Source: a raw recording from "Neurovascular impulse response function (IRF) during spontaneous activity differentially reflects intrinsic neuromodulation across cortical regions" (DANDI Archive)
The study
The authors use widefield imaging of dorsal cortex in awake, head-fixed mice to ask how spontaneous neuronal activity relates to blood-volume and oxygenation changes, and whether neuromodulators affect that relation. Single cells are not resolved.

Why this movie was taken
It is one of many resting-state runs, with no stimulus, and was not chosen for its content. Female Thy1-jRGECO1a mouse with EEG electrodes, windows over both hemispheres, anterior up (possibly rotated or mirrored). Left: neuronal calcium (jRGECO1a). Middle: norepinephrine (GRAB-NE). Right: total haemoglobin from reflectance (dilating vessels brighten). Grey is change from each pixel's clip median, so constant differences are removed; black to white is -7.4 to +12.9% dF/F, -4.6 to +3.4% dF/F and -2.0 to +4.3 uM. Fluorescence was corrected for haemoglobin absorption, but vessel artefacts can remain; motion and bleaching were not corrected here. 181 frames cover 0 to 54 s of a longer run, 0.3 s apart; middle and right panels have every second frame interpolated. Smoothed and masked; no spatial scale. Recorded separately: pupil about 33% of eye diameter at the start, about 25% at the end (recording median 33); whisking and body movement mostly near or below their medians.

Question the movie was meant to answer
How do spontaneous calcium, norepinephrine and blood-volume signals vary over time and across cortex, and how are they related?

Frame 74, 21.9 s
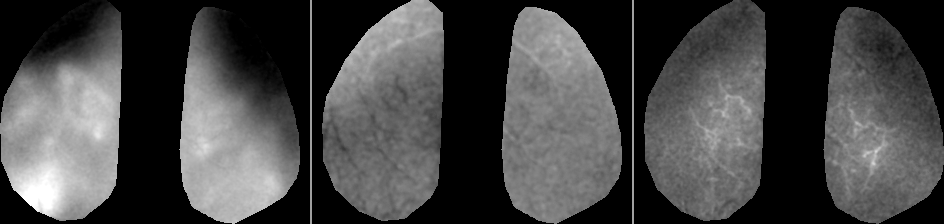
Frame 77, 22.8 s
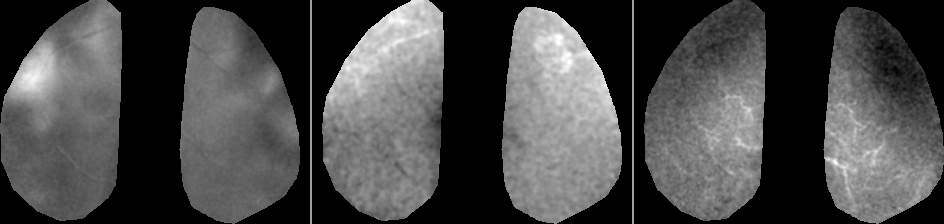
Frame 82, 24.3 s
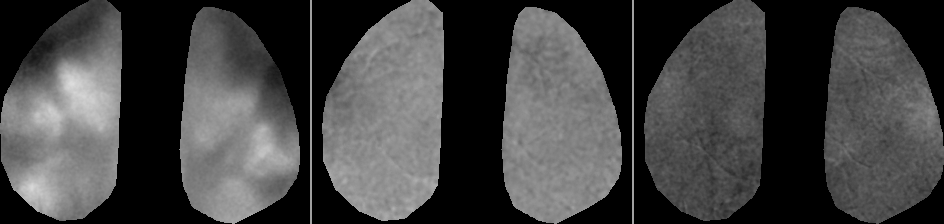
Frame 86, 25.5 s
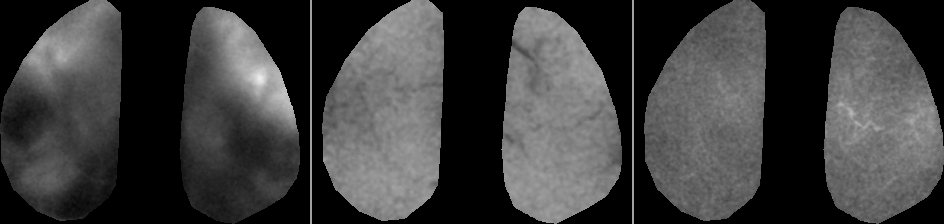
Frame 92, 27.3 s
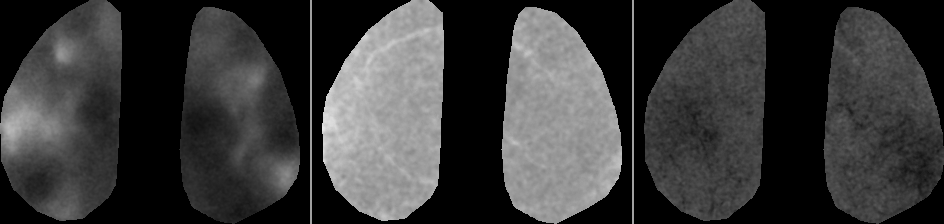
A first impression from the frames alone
Different segments of one arterial tree dilate in different episodes. Seen: at 21.6 s the posterior fork is brightest. At 25.5 and 29.1 s mainly the medial-anterior segment is bright. At 36.0-36.9 and 48.0 s the whole tree is bright. One pial tree therefore does not behave as a single unit. Inference: each segment may be recruited by the cortex beneath it, with conduction along the wall failing in small events and succeeding in large ones. The notes treat the tree mostly as one responding vessel.

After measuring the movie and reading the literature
One artery's branches sometimes dilate separately
In a resting mouse, the branches of one brain-surface artery mostly widened together, but in 3 of 10 dilation peaks two sibling branches differed clearly; why they differed is not established.

What speaks against the fuller story comes first. The tests it needs, wall diameter, flow direction and blocked conduction, cannot be run on this movie. Of those that can, three came out against it. In this movie arms did not disagree more often in small events (1 of 5 smaller peaks, 2 of 5 larger). The calcium match was absent in both other runs of the same mouse. Once each arm's surrounding tissue signal was removed, calcium explained little of what was left (r 0.25).

What is seen is simpler. A surface artery has a medial arm, a posterior fork and a lateral arm, probably the trunk (inferred from layout). Usually all brighten together: 83% of noise-scaled variance is shared and 8% sets medial against posterior. In 3 of 10 dilation peaks the medial and posterior arms differed by more than three noise SD: posterior leading at 21.6 s, medial at 18.0 and 25.2 s (images). The first reader's 29.1 s example is weak, while 36 and 48 s do involve the whole tree. Discordant peaks were rarer in the other two runs, 1 of 13 and 1 of 9. Another mouse had 8 of 14, but there the traced vessels may not be one arterial tree.

Image shift and random noise are unlikely, given small shift-like profiles and quiet off-vessel traces. Tissue haemoglobin is a real contributor: regressing it out lowers the difference variance from 0.49 to 0.22, still above the noise of 0.06. Median subtraction cannot make arms differ over time; smoothing can mix vessel with tissue, and aliased heartbeat was not tested. Contrast is not diameter.

Cause is inferred. In this movie the arm difference follows nearby calcium about a second earlier (r about 0.5-0.6), and filtered calcium has the matching sign in 3 of 3 discordant peaks, too few to be convincing (p 0.125). Unfiltered calcium at 25.2 s points the other way, and the match is only in the top 3% of random pixel pairs. Uneven local demand over a shared drive is my leading account, at about even odds.

The nearest opened paper, PMC12337775, already shows graded, strength-dependent recruitment of arterial networks with decay over distance. What remains is a descriptive resting example of sibling arms differing in a minority of events. I found no paper describing it, but the search was limited and the source paper could not be read.

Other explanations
1. Tissue haemoglobin or scattered light imitates much of the arm difference (20%). For: vessel and flank differences correlate at 0.82-0.85; regressing flank tissue cuts difference variance from 0.49 to 0.22. Against: the rest still exceeds noise (0.06), and thin ridges survive flank subtraction.
2. Arms fed partly from different sources (for example through an anastomosis), or wall-intrinsic vasomotion not driven by local calcium (20%). For: the calcium match fails in two runs. Not testable: no flow or wall data.
3. Conduction failing in small events and succeeding in large ones (5%). Against: in this movie discordance was not commoner in small peaks, 1 of 5 smaller against 2 of 5 larger; mean difference 0.63 against 0.67; LAT supralinearity (t 3.1) vanishes without the two large events (t 0.55); no consistent step at the junction. For: mean difference was larger in smaller peaks in the two other same-mouse runs (0.84 vs 0.66; 0.86 vs 0.36), but with 1 discordant peak each.
4. Movement, focus, noise or display (3%). Against: small odd profile, off-vessel nulls.
5. Norepinephrine: correlation -0.23 to -0.27, p 0.03-0.10; vessel contamination of the sensor makes it uninterpretable.

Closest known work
Nearest: PMC12337775 (opened, passages read). Awake mice, two-photon and widefield HbT: evoked arterial dilation decays gradually over >1 mm, stronger optogenetic drive recruits more of the network, and connexin deletion roughly halves the spread. Same: graded recruitment of an arterial tree in HbT. Differs: evoked, causal and averaged, with spontaneous vasomotion treated as background. Left as new: only a descriptive single-event count of discordance between sibling pial arms at rest (3 of 10 peaks in one movie).
PMC8270975 (opened, passages read): variable dilation onsets across arbors; suggests pial dilation integrates retrograde signals from several penetrating arterioles. Differs: stimulus-evoked, mostly along depth.
PMC12604857 (opened, passages read): resting HbT and single-arteriole vasomotion; no sibling-arm comparison in those passages.
PMC7481125 (not opened, abstract): retrograde pial dilation to stimuli. PMC6286957 (not opened, abstract): gap junctions and pial dilation.

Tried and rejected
- First off-vessel null had wrong bounds and gave no traces; redone in a check. A check was a failed script.
- Small-versus-large event test: did not support failed conduction in this movie.
- Supralinear LAT response: rests on two events.
- Lag between arms: all peaks at zero lag with 0.6 s samples, so direction cannot be read.
- Circular-shift p values for calcium (0.015-0.016) sit at the floor of the test; the spatial null (0.031) is less impressive.
- Event-by-event raw calcium: mixed.
- Cannot be run here: diameter, flow direction, endothelial block; calcium matching in the mutant-sensor mouse (no calcium panel).
- Processing: the per-pixel median only removes constants, so cannot create time differences. Haemoglobin was taken every 6th frame, without averaging stated, so heartbeat or breathing could alias, probably into all arms alike; not tested. Smoothing (0.8-1.5 px) and any reflectance blur mix vessel with tissue. The 54 s excerpt limits event counts.

